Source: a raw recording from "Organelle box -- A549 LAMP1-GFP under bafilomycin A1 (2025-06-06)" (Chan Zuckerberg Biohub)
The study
Live, uninfected A549 human lung adenocarcinoma cells, GFP-tagged at the endogenous LAMP1 gene, were given bafilomycin A1 (5 or 50 nM), which blocks lysosomal acidification, or the vehicle DMSO, either about 3 h or about 20 h before imaging. Each of the six conditions has one well and nine fields; fields of a well may overlap and are not independent replicates.

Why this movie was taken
It is one field of well 06, 50 nM bafilomycin given 3 h before the first frame. It was not chosen for what it shows and may be uneventful. Top left: LAMP1-GFP (lysosome marker). Top right: brightfield, one plane. Bottom left: nuclear stain. Bottom right: merge, GFP green, nuclei magenta. Spinning-disk confocal, 0.349 µm per pixel. Only four frames, at 3, 4.65, 5.65 and 6.65 h after treatment, so cells can move, divide or detach unseen between them. GFP is a maximum projection that may not span the whole cell depth. Fluorescence is reduced in size and shown with gamma 0.7 and fixed contrast; the brightest parts can saturate. Bleaching, drift and focus are uncorrected.

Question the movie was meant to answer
Do the brightness, size, number or position of LAMP1-GFP structures, or the look of the cells, change between 3 and 6.65 h after 50 nM bafilomycin A1, and how do they compare with vehicle, the lower dose and the longer treatment?

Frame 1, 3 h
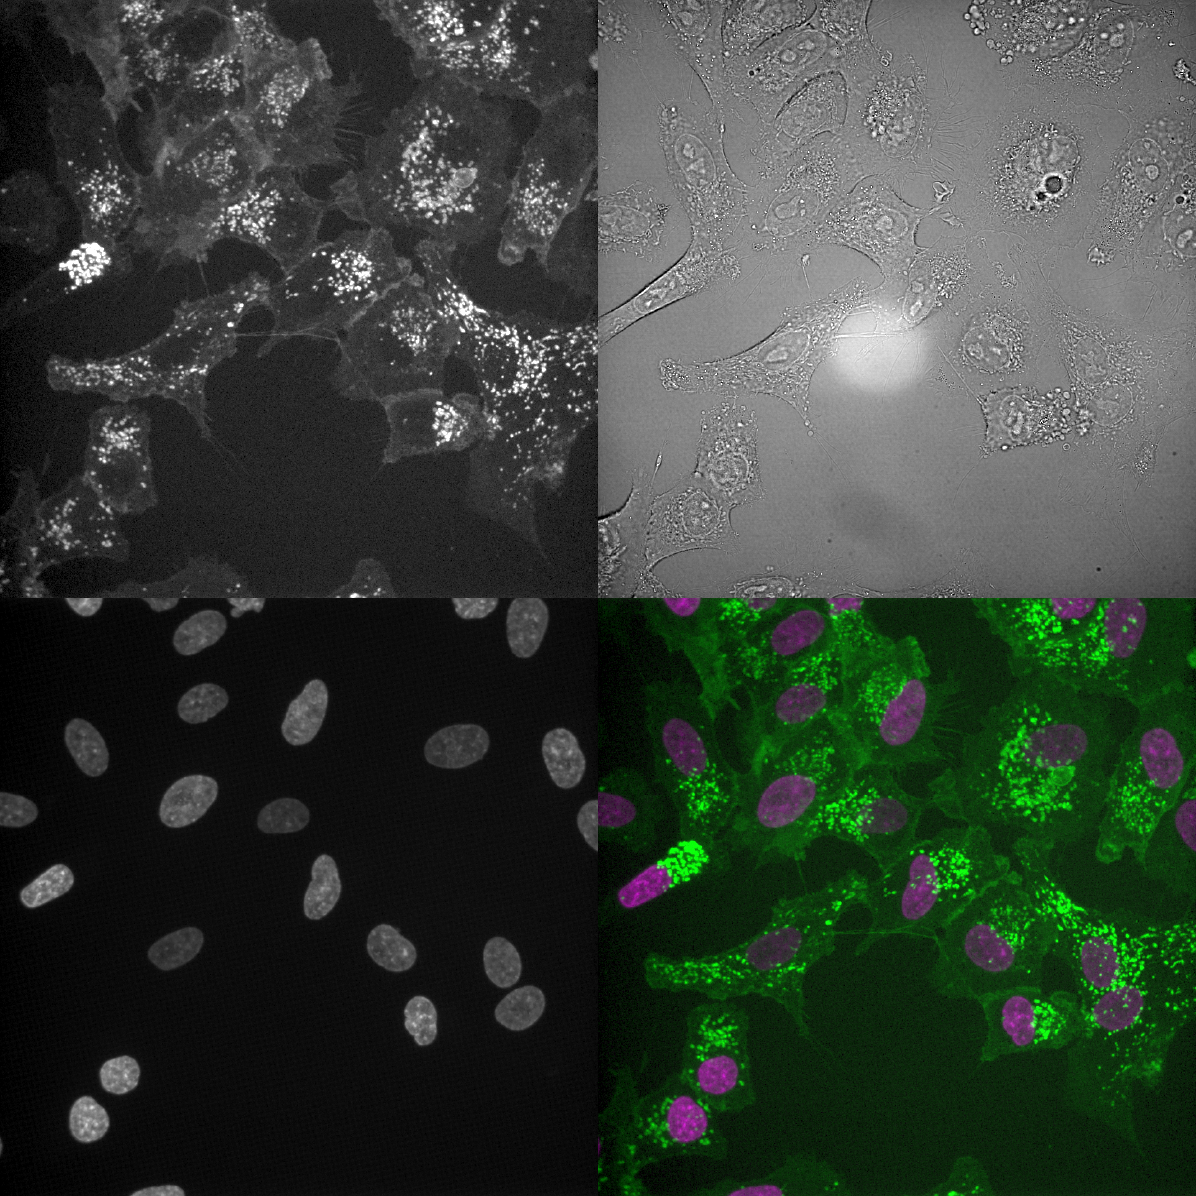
These A549 cells carry LAMP1-GFP from the endogenous gene, so the reporter follows a glycoprotein of the late endosome and lysosome membrane, not lysosomal pH. Normally the V-ATPase pumps protons into these compartments, and the acid lets hydrolases digest endocytic and autophagic cargo. Bafilomycin blocks the pump's proton-carrying sector; in other cells the lumen then loses its acidity over hours [PMC7972315], degradation stalls, and lysosome size and position can change. The movie asks whether such changes develop between 3 and 6.65 h.

By now the drug has acted for 3 h, so this is not an untreated baseline. Most cells hold many discrete LAMP1 structures gathered beside the nucleus, where dynein usually brings lysosomes along microtubules, but the elongated cell spreads them along its length and one narrow cell packs them into a very bright cap. LAMP1 also faintly outlines cell edges and fine protrusions, consistent with a small surface pool. Several cells carry clusters of clear round beads along one margin, bulging past the cell body and without bright LAMP1 spots of their own, so these are probably surface blebs rather than swollen lysosomes. The broad cell is different: a vacuole 5–6 µm across lies beside its nucleus with a LAMP1 rim, which makes a swollen endolysosome likely. The cells are mostly spread, and their nuclei are intact and in interphase, though a few are indented or lobed, so there is no widespread death. Vehicle cells at the same hour hold equally discrete, juxtanuclear spots of similar apparent width, about 2 µm at this resolution, so the general LAMP1 pattern is not a bafilomycin signature.

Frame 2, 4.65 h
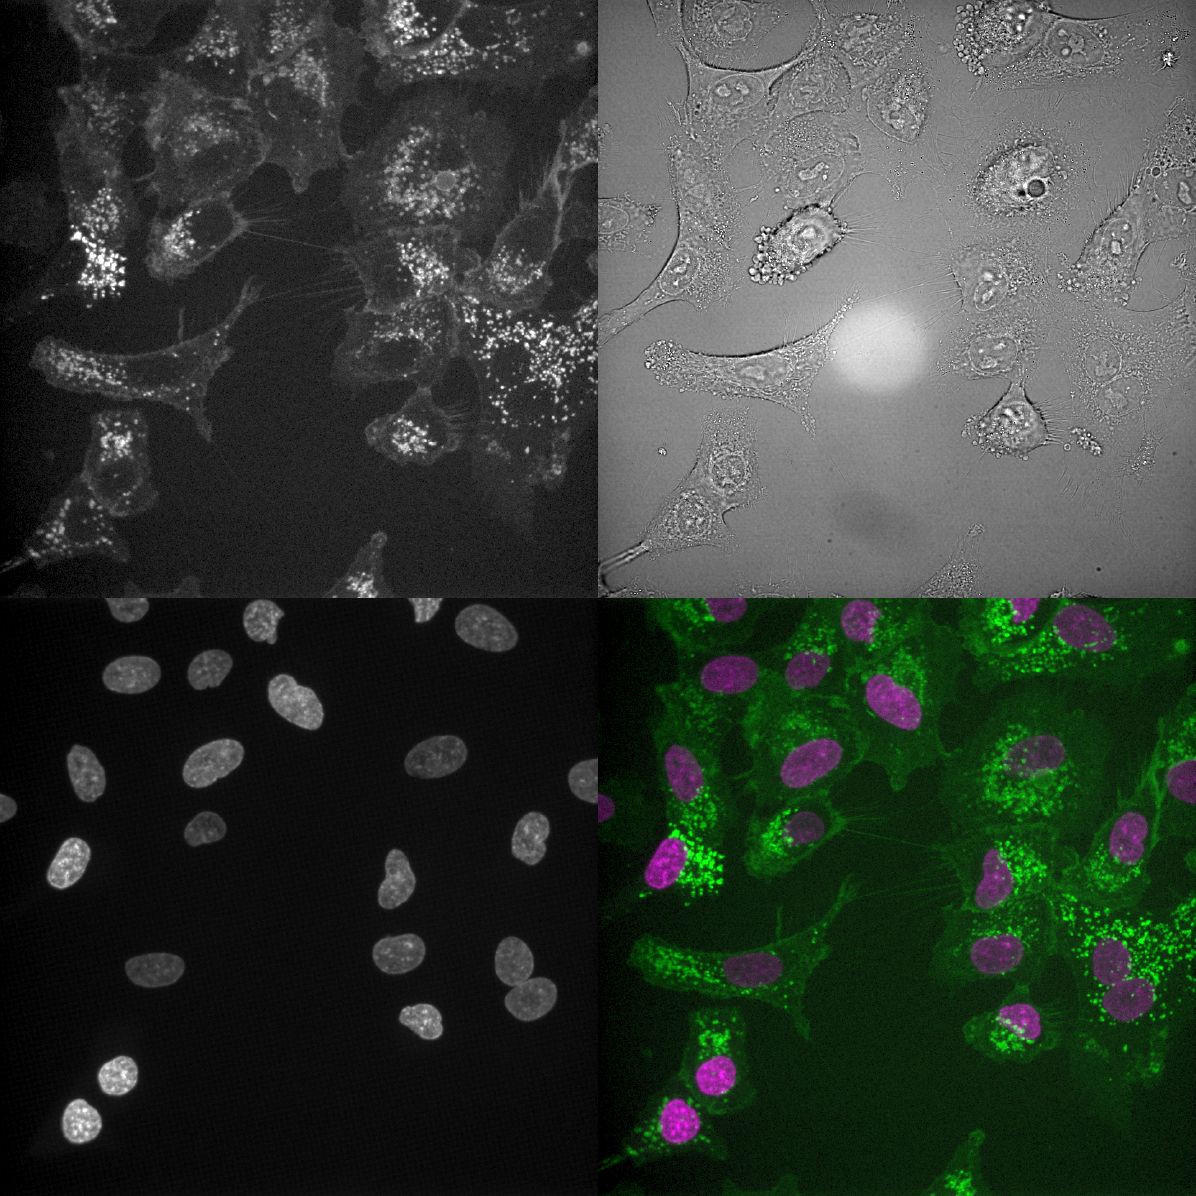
The cells are migrating and changing shape while their lysosomes move with them, so microtubule transport and actin-driven motility are probably still working after 4.65 h in bafilomycin. One upper-central cell has contracted into a compact oval body whose margin bulges with clear surface blebs, as expected where cortical tension drives the membrane off the actin cortex. A neighbour has moved away from it; thin membrane strands, probably retraction fibres, span the gap. A cell beside the binucleate cell has also contracted, leaving a cluster of its blebs behind on the substrate. The elongated cell's LAMP1 structures now favour one arm, leaving the other sparse, and the narrow cell's tight bright cap has loosened into separate spots. These opposite shifts argue against one shared move inward or outward.

The large vacuole in the broad cell persists and keeps its LAMP1 rim, supporting a swollen endolysosome that has neither shrunk nor fused away. Many LAMP1 spots look dimmer, but LAMP1-GFP also fades in vehicle cells over this interval, so bleaching or focus is a sufficient explanation. Nuclei remain in interphase, some more indented, without widespread death.

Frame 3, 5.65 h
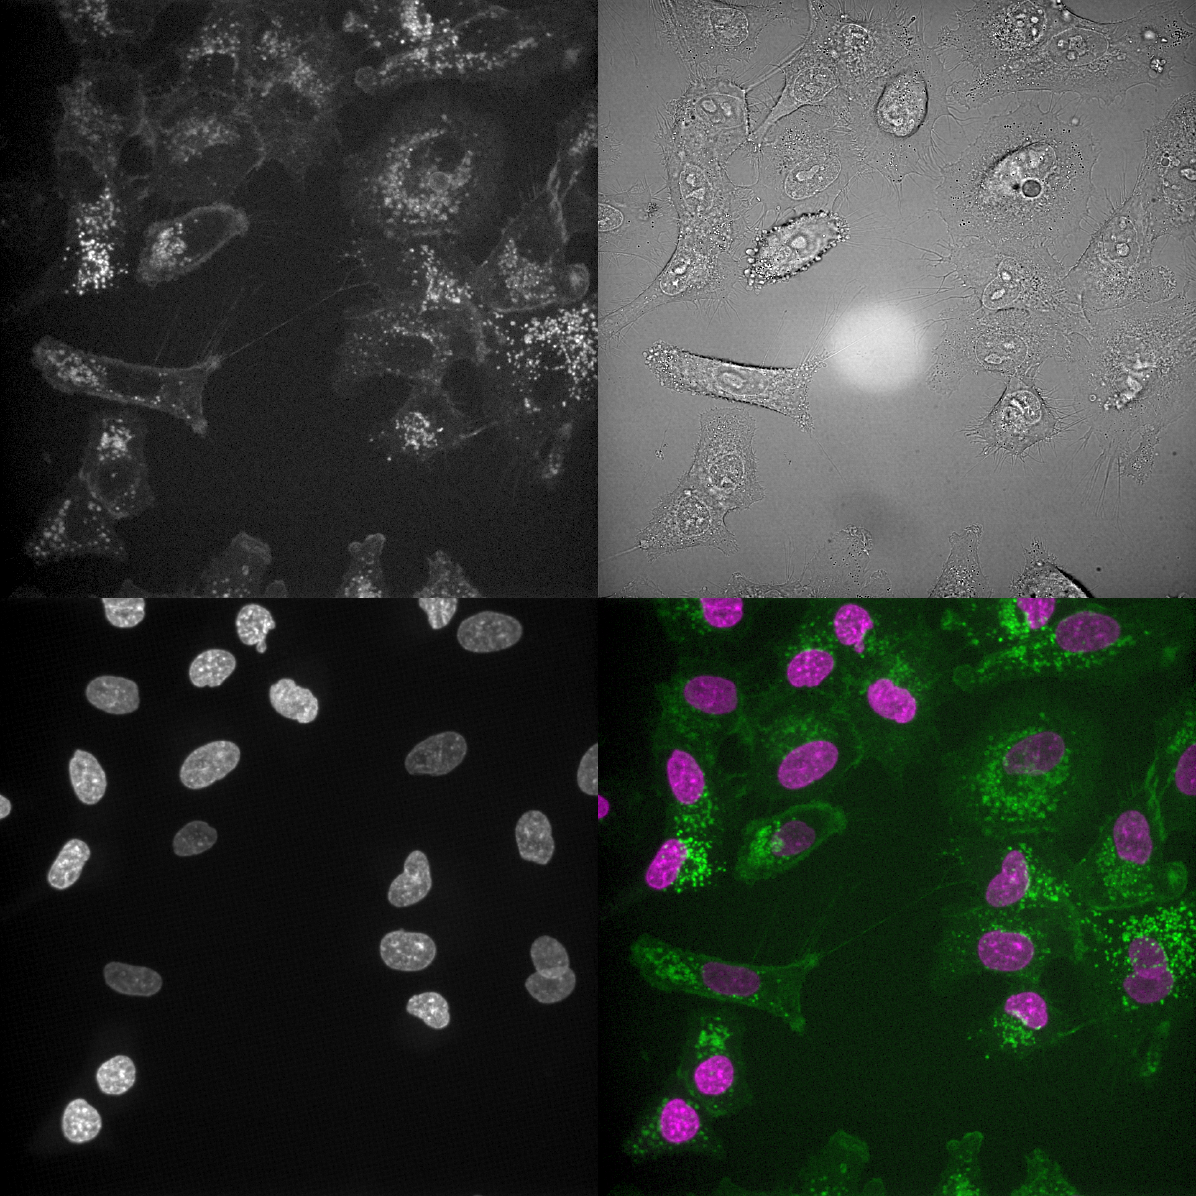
The cells keep remodelling their adhesions and carrying their lysosomes with them, so 5.65 h in bafilomycin has not stopped motility. The elongated cell has pulled in its upper arm, leaving a long thin strand, probably a retraction fibre, toward the central cells. The large cell with two nuclei has partly withdrawn: its nuclei now overlap in projection, its LAMP1 spots crowd closer around them, and a LAMP1-bearing peripheral remnant remains near its former edge. That crowding probably follows shrinkage of the cell as much as any dynein-driven transport. Near the upper border another cell has heaped its body into a compact oval while its thin margin still appears spread. The bleb clusters have gone from several cells, which now bear fine projections or retraction fibres, although the oval upper-central cell still blebs. Along the lower border, other cells extend broad protrusions into open space.

The broad cell's vacuole still has a distinct LAMP1 rim at unchanged size, so the endolysosome reading holds. LAMP1 spots are dimmer in many cells, again as in vehicle, so lysosome loss is not established. Nuclear stain rises in most cells and more than doubles in a few upper nuclei; vehicle nuclei brighten at least as much over this hour, which points to dye uptake rather than bafilomycin. One lobed nucleus now carries a bud on a narrow neck, but none shows mitotic or fragmented chromatin.

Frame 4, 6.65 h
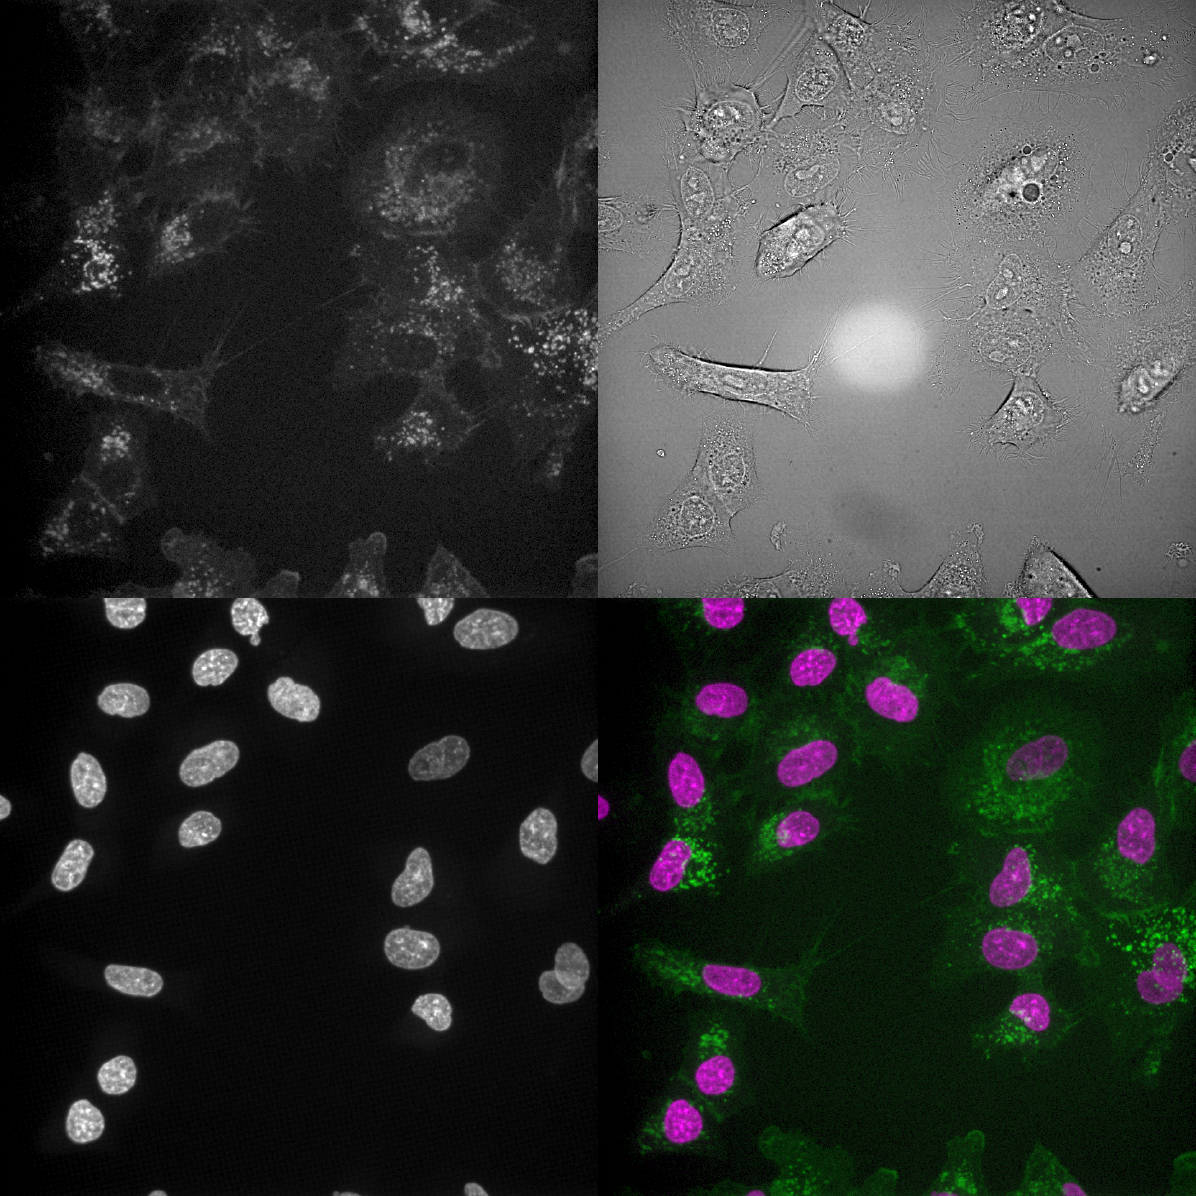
The cells contract and respread independently, so motility continues 6.65 h into bafilomycin. The cell near the upper border that was compact at 5.65 h has flattened again, showing that its contraction was reversible rather than a step toward death, while a cell to its left has drawn into a dense, vesicle-rich body. The oval upper-central cell stays compact but has lost its bead-like surface blebs and bears fine projections, probably after its cortex re-attached to the membrane. The binucleate cell narrows further but keeps bright LAMP1 spots, and the lower-border cells advance, bringing nuclei into view.

LAMP1 structures remain discrete and mostly juxtanuclear, with no shared enlargement. The broad cell's vacuole persists, its LAMP1 rim now faint along with the rest of the reporter. Surface and spot signals are fainter in many cells, but vehicle cells fade by a similar fraction, so bleaching or focus, rather than a response to the drug, is the simplest reading. Nuclear stain rises about 2.6-fold in the oval and elongated cells within this hour but little in the broad cell, suggesting cell-to-cell differences in dye uptake or efflux. Some vehicle nuclei also brighten in late, uneven steps, though less steeply, so this need not reflect bafilomycin. The budded nucleus remains connected to its bud.

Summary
LAMP1-GFP marks late endosome and lysosome membranes, which these A549 cells position by balancing microtubule transport against changes in cell shape. Bafilomycin should already have blocked the V-ATPase, but this reporter does not show pH. At 3 h, most cells hold discrete LAMP1 spots beside the nucleus, the elongated cell spreads them along its length, one narrow cell packs them into a bright cap, and several cells carry surface blebs. By 4.65 h that cap has loosened, and the oval cell has drawn in and blebs, with thin strands, probably retraction fibres, spanning the gap to its neighbours. By 5.65 h the elongated cell has withdrawn an arm, the binucleate cell has started to shrink, a cell near the top has compacted, and most other blebs have gone. By 6.65 h the cell near the top has flattened again, while the oval cell remains compact but has lost its blebs. Lower-border cells advance from 4.65 h onward. Motility therefore persists without widespread death. No mitosis appears, but four frames could miss divisions.

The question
Between 3 and 6.65 h this field shows no LAMP1 change that vehicle lacks. Mean LAMP1-GFP falls by about 45%, against 36–42% in two vehicle fields and 43% in one 5 nM field, so bleaching or focus is the simplest explanation. Apparent spot width stays near 2 µm in all of them, although changes below this resolution would be missed. LAMP1 signal ends nearer the nuclei on average (about 6.6 to 4.7 µm), but vehicle and 5 nM shift the same way by about 1 µm; here the binucleate cell's shrinkage probably adds to it. Contraction and respreading also occur in vehicle. After 20 h at 50 nM, one field already shows weaker spots and relatively more surface or diffuse LAMP1 at its first frame, a possible late effect. The 20 h vehicle field viewed lost most of its cells to rounding and blebbing by the end, so survival is not a safe drug readout. These are few fields, with one well per condition, and any change before 3 h was not recorded.

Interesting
1. The oval and elongated cells have dim nuclei until 5.65 h, then brighten about 2.6-fold by 6.65 h, while the broad cell stays dim; a few upper nuclei made their jump an hour earlier. Vehicle nuclei also brighten unevenly, so bafilomycin is not required. Dye efflux may fall, or permeability rise, at different times in different cells. If the stain is a Hoechst dye, ABCG2 is a candidate pump, and A549 cells are known to vary in ABCG2-linked dye exclusion [PMC5113006]. Test with an ABCG2 inhibitor and a viability dye.

2. The broad cell's 5–6 µm vacuole persists in all four frames with a LAMP1 rim, clear to 5.65 h and faint at 6.65 h as the reporter fades. It is probably a swollen endolysosome. It was present by 3 h, and in other cells bafilomycin prevents rather than causes the large vacuoles induced by PIKfyve inhibition [PMC6150535], so one such cell cannot be credited to the drug. Test with z-stacks, a fluid-phase dextran and imaging from before treatment.

3. One nucleus near the upper border is lobed from 3 h and carries a bud on a narrow neck by 5.65 h, still connected at 6.65 h. It could reflect a weakened lamina, squeezing during migration or an earlier division error. Vehicle fields also contain lobed nuclei, so the drug need not be the cause. The bud is fairly certain, its origin is not. Test with lamin staining and frequent imaging in vehicle and drug.

